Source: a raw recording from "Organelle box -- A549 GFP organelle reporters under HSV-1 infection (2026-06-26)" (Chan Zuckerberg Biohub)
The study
Live A549 human lung adenocarcinoma cells, each well carrying one GFP-tagged organelle marker, are filmed uninfected or after adding mCherry-tagged herpes simplex virus 1 (HSV-1) at MOI 3.

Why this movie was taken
It is one of 32 infected fields (wells B1, C1) with the NPM1 marker, alongside 9 uninfected fields (well A1), in a collection covering several organelle markers. This field is from infected well C1 and was not chosen for what it shows. Top left: GFP-tagged NPM1, a nucleolus marker, as a maximum projection that may not span the cells' whole depth. Top right: label-free phase, one plane. Bottom left: the virus's mCherry, which fills infected cells, one plane. Bottom right: Hoechst (DNA), one plane. Spinning-disk confocal, 0.352 µm per pixel. Seven frames, at 0, 3, 6, 9, 12, 15 and 18 h after virus was added; cells can move, divide or detach unseen between frames. Contrast is fixed; fluorescence is reduced in size and shown with gamma 0.7, and the brightest parts can saturate. Bleaching, drift and focus are uncorrected. Fields of one well may overlap.

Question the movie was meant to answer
Over 18 h after virus is added, do the NPM1 signal, DNA stain, viral mCherry and cell appearance change, and if so when and in which cells?

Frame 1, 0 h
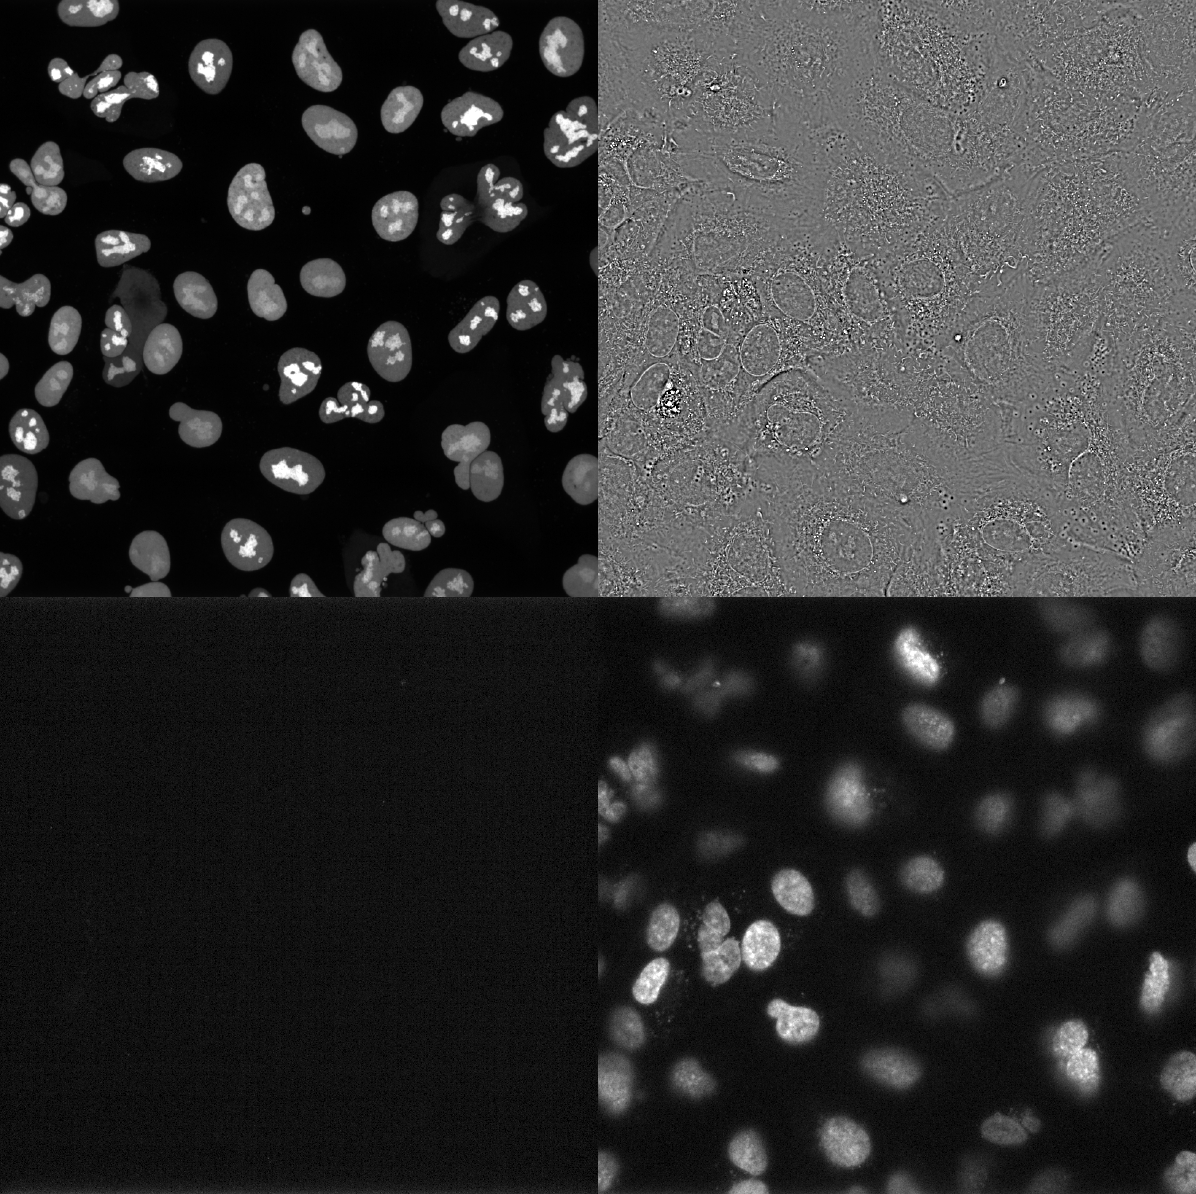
These A549 cells are still in their pre-infection state, and the nucleolus is the organelle under test. NPM1 concentrates in the outer, granular part of the nucleolus, where ribosomal subunits are assembled, and it exchanges continually with the nucleoplasm. Nucleolar shape depends on ongoing rRNA synthesis. HSV-1 delivers its genome into the nucleus and builds replication compartments there, and in other work it has been shown to push host chromatin outward and to disperse or remodel nucleolar proteins. The experiment asks whether and when that happens here, with mCherry reporting viral gene expression cell by cell.

No cell shows mCherry above background, as expected before viral proteins can accumulate. NPM1 fills compact, irregular nucleoli over a dimmer nucleoplasmic pool, but its level varies widely: some nucleoli saturate, while other nuclei are dim with low-contrast nucleoli, probably reflecting unequal tagged-protein expression. A few cells also carry faint cytoplasmic NPM1. Several nuclei are lobed or fragmented, with small satellite bodies; because this precedes any viral effect, it must be counted as baseline abnormality. Hoechst shows mottled chromatin filling the nuclei, though single-plane focus makes its brightness hard to compare between cells. In phase, the cells form a flat, well-spread, nearly confluent sheet, with few rounded cells.

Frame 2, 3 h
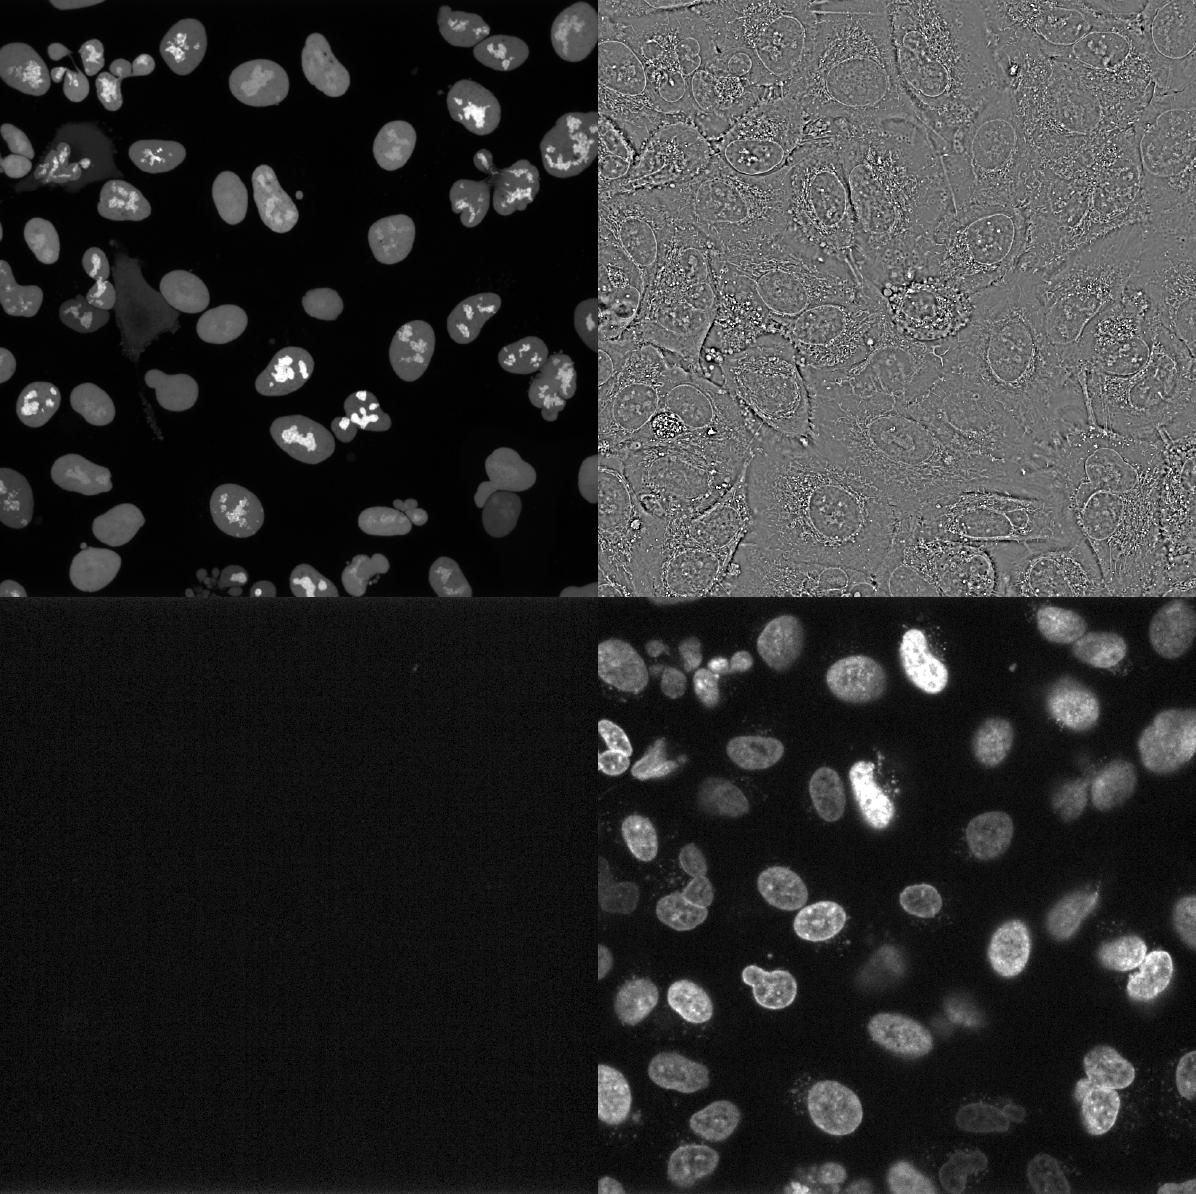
The nucleoli begin to change before any mCherry is detectable. In many strongly tagged nuclei, smooth, near-saturated NPM1 bodies have become dimmer and more ragged, broken into small pieces. In several weakly tagged nuclei, NPM1 is now almost even; such nuclei rise from about 2% to nearly a fifth of the field. A few nucleoli remain bright and compact, so the response varies between cells.

This probably reflects looser granular-component organisation, with some NPM1 exchanging into the nucleoplasm. Uninfected fields hardly change over the same interval: almost none of their nuclei become even, and mean nuclear NPM1 falls by 3–7%, against about 23% here. Bleaching is therefore unlikely to be the main cause. Early HSV-1 activity could be, since viral genes can be expressed before the fluorescent reporter is visible. Stress from inoculation is not excluded, because it is not stated whether the uninfected wells were handled identically.

Hoechst now resolves nuclear rims, bright foci and dark nucleolar gaps, but sharper focus could explain this, and rim-like nuclei are no commoner than in some uninfected fields. It is not yet evidence of viral chromatin displacement. The cells remain attached and mostly spread, without widespread rounding.

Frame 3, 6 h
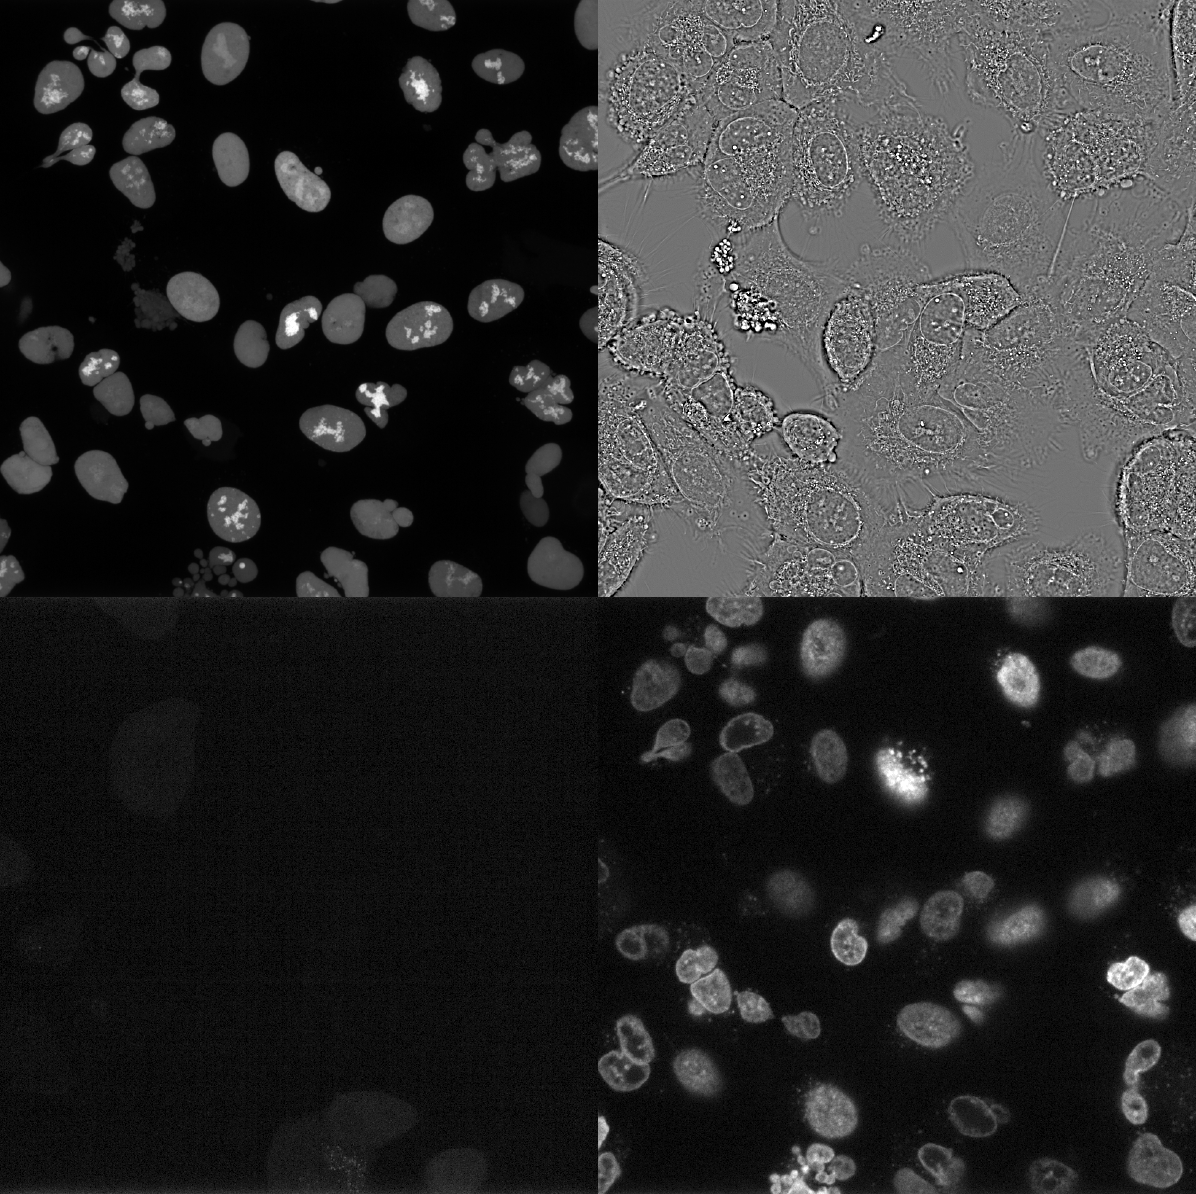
Viral gene expression is now detectable, and the nuclei of those cells are being reorganised. Faint mCherry fills a handful of cells, and most of them contain a nucleus whose Hoechst signal has retreated to a thin rim and a few foci. This fits replication compartments growing in the nuclear interior and pressing host chromatin outward, as known for HSV-1 (PMC6832731). Neighbouring filled nuclei argue against focus as the cause. Some hollow nuclei lack clear mCherry, so chromatin displacement may precede reporter detection.

NPM1 is smooth in several hollow nuclei, consistent with nucleolar dispersal, but one mCherry-positive cell keeps nucleolar fragments, so loss is uneven. Many unlabelled cells retain bright nucleoli, yet across the field nuclei with nearly even NPM1 have doubled since 3 h, to about a third, and most of these lack mCherry and a chromatin rim. Nucleolar loosening is therefore continuing, largely ahead of the reporter; it stays rare in uninfected fields.

The sheet has opened gaps over roughly a tenth of the field, and several cells have contracted, whereas gaps in uninfected fields are closing. A cell with cytoplasmic NPM1 has probably died, leaving weakly tagged blebs without clear mCherry, so its death cannot be assigned to infection.

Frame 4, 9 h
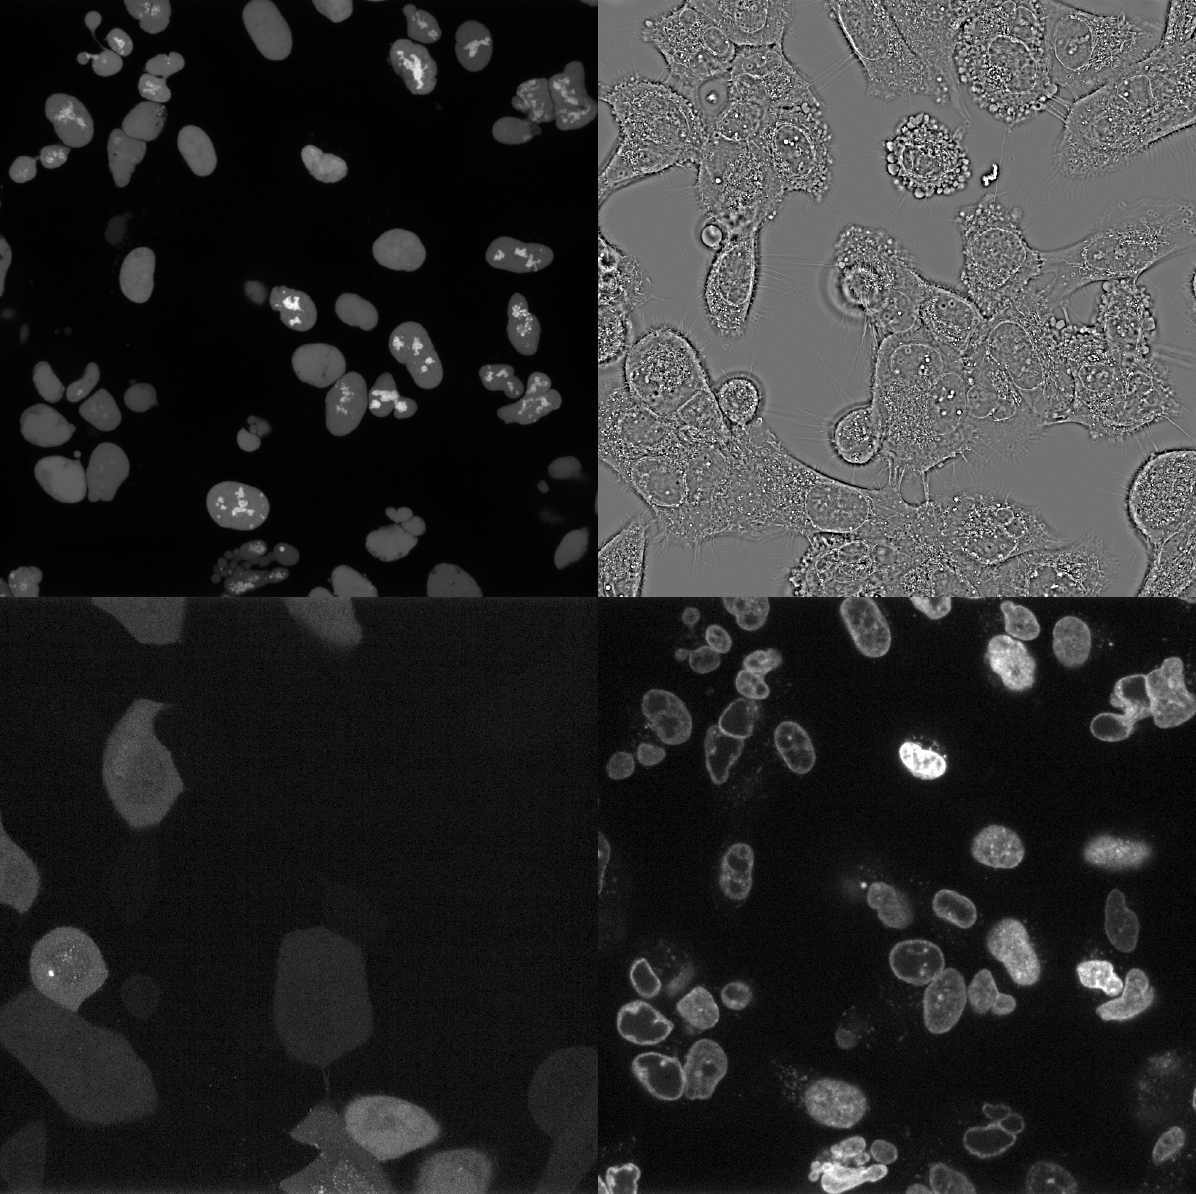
Viral gene expression is rising and spreading through the population. mCherry is clearly stronger in cells that were barely detectable at 6 h, and faint signal has appeared in several others, so infection is advancing asynchronously.

One cell now links the changes. The mCherry-positive cell that kept nucleolar fragments at 6 h has two hollow nuclei with almost even NPM1. Its nucleoli probably dispersed as replication compartments filled the interior. Other bright mCherry cells also combine rim-like chromatin with smooth NPM1, while many mCherry-negative cells keep bright nucleoli, which argues against bleaching as the main cause. In one faintly positive cell, apparently binucleate, one nucleus is hollow and smooth while the other keeps chromatin and nucleolar fragments, so progression may differ even between nuclei.

Gaps have widened and more cells have rounded. One mCherry-negative cell has contracted and blebbed around a compact, intensely Hoechst-stained nucleus with little nucleolar contrast. It is probably dying, whether or not it is infected.

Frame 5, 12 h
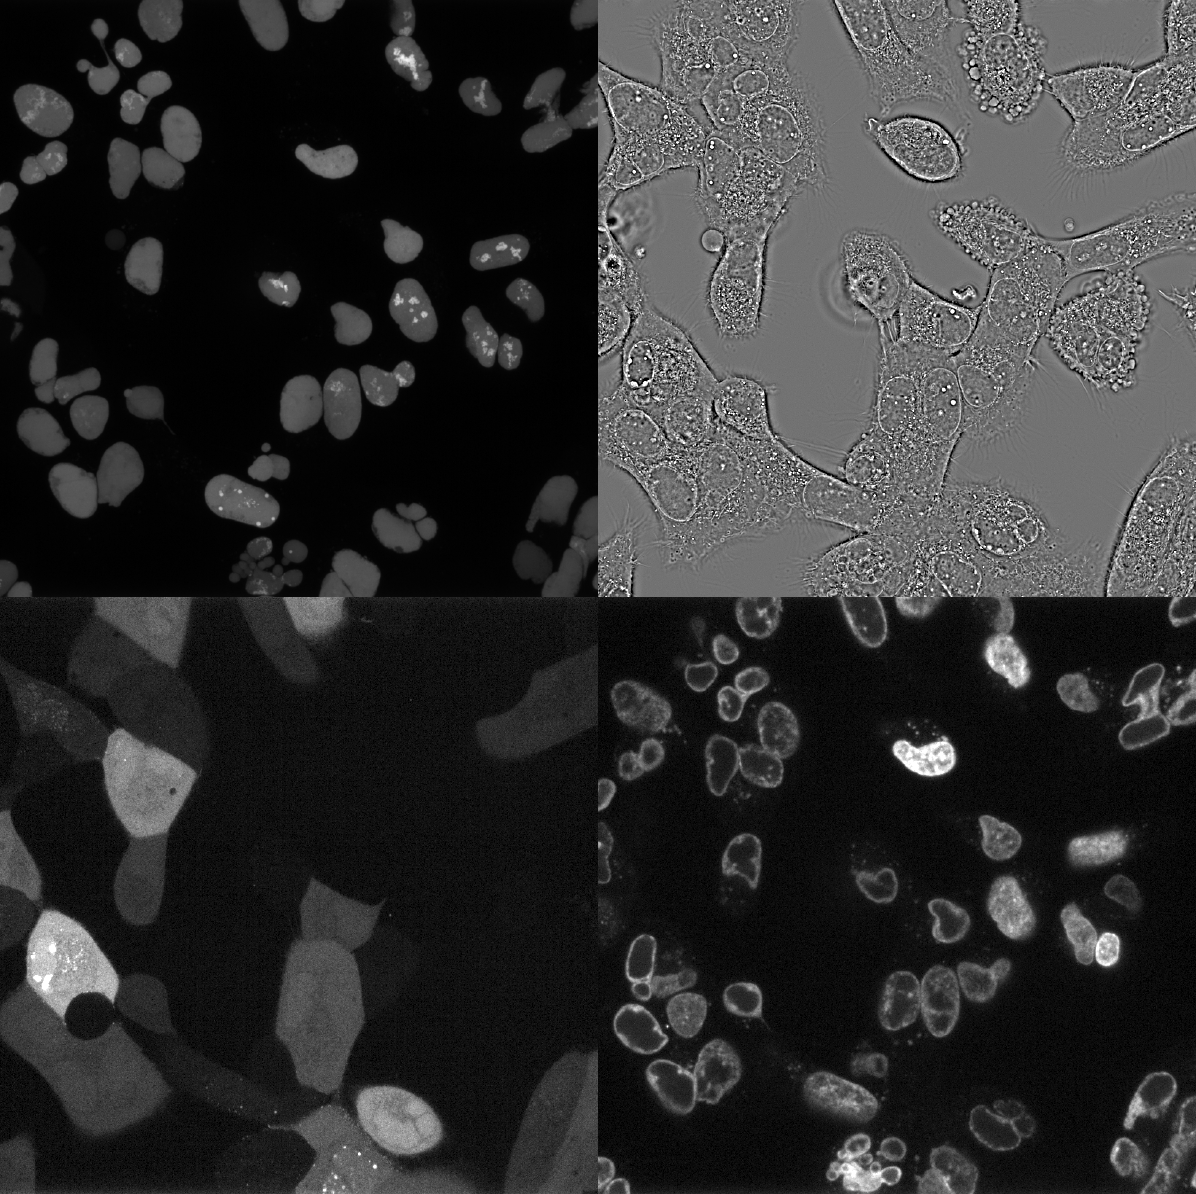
Viral gene expression now reaches much of the population. mCherry strengthens in the established cells, some with bright puncta of unknown nature, and appears in many neighbours. Nuclear remodelling follows suit: in the binucleate cell, the lagging nucleus now has large chromatin-poor areas and nearly even NPM1, so its two nuclei are converging. A newly positive, multinucleate or lobed cell has lost most of its nucleolar contrast as its chromatin became rim-like. It was already partly hollow at 9 h, supporting chromatin displacement before detectable reporter.

Nucleolar breakdown has intermediate stages: one large nucleus, apparently in a faintly positive cell, has exchanged branched nucleoli for small, separate NPM1 foci while its chromatin remains mottled. Several mCherry-negative cells keep bright nucleoli, so dispersal still tracks infection.

Infected cells mostly remain attached, so nuclear takeover precedes widespread detachment. The contracted, mCherry-negative cell I called probably dying has lost its blebs and elongated, although its Hoechst remains intense; that argues against imminent death.

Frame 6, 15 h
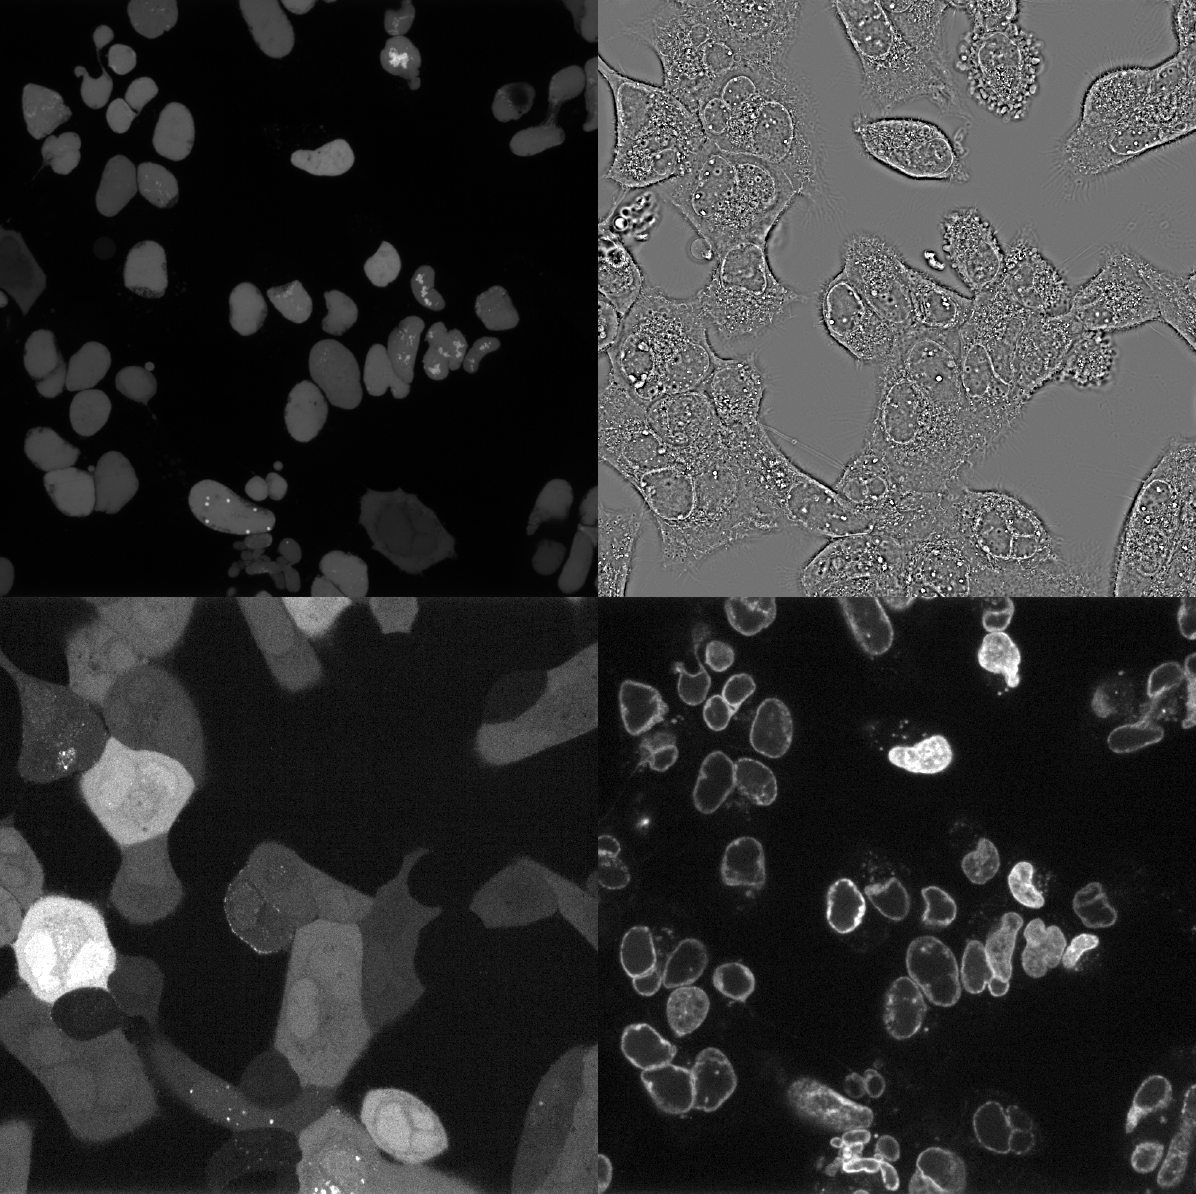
Infection is reaching a later stage, in which NPM1 can lose even its nuclear confinement. One bright mCherry cell with a hollow, lobed nucleus held smooth NPM1 at 12 h. NPM1 now fills its cytoplasm, slightly brighter there than in the nuclear lobes, yet the cell's total NPM1 signal is nearly unchanged, so the tagged protein has moved rather than been destroyed or bleached. Its chromatin rims persist, and mCherry is not released but has become more concentrated in the nucleus than at 12 h. That argues against gross rupture; altered transport, cleavage of the GFP tag or a limited leak past nucleus-bound mCherry could explain it. A second mCherry-positive cell, at the field's edge, had only a trace of cytoplasmic NPM1 at 12 h and is now also diffusely filled.

Remodelling also continues in later cells: one faintly positive cell has lost its last nucleolar fragments as mottled chromatin became rim-like and mCherry strengthened. The large nucleus with small NPM1 foci still keeps them, so that stage can last hours.

The brightest cell now also concentrates mCherry in its two nuclei, which still hold their NPM1, so nuclear build-up of the reporter does not itself mean NPM1 loss. Several mCherry-negative cells, some contracted and blebbed, retain bright nucleoli and filled chromatin, so rounding alone does not mark nuclear takeover.

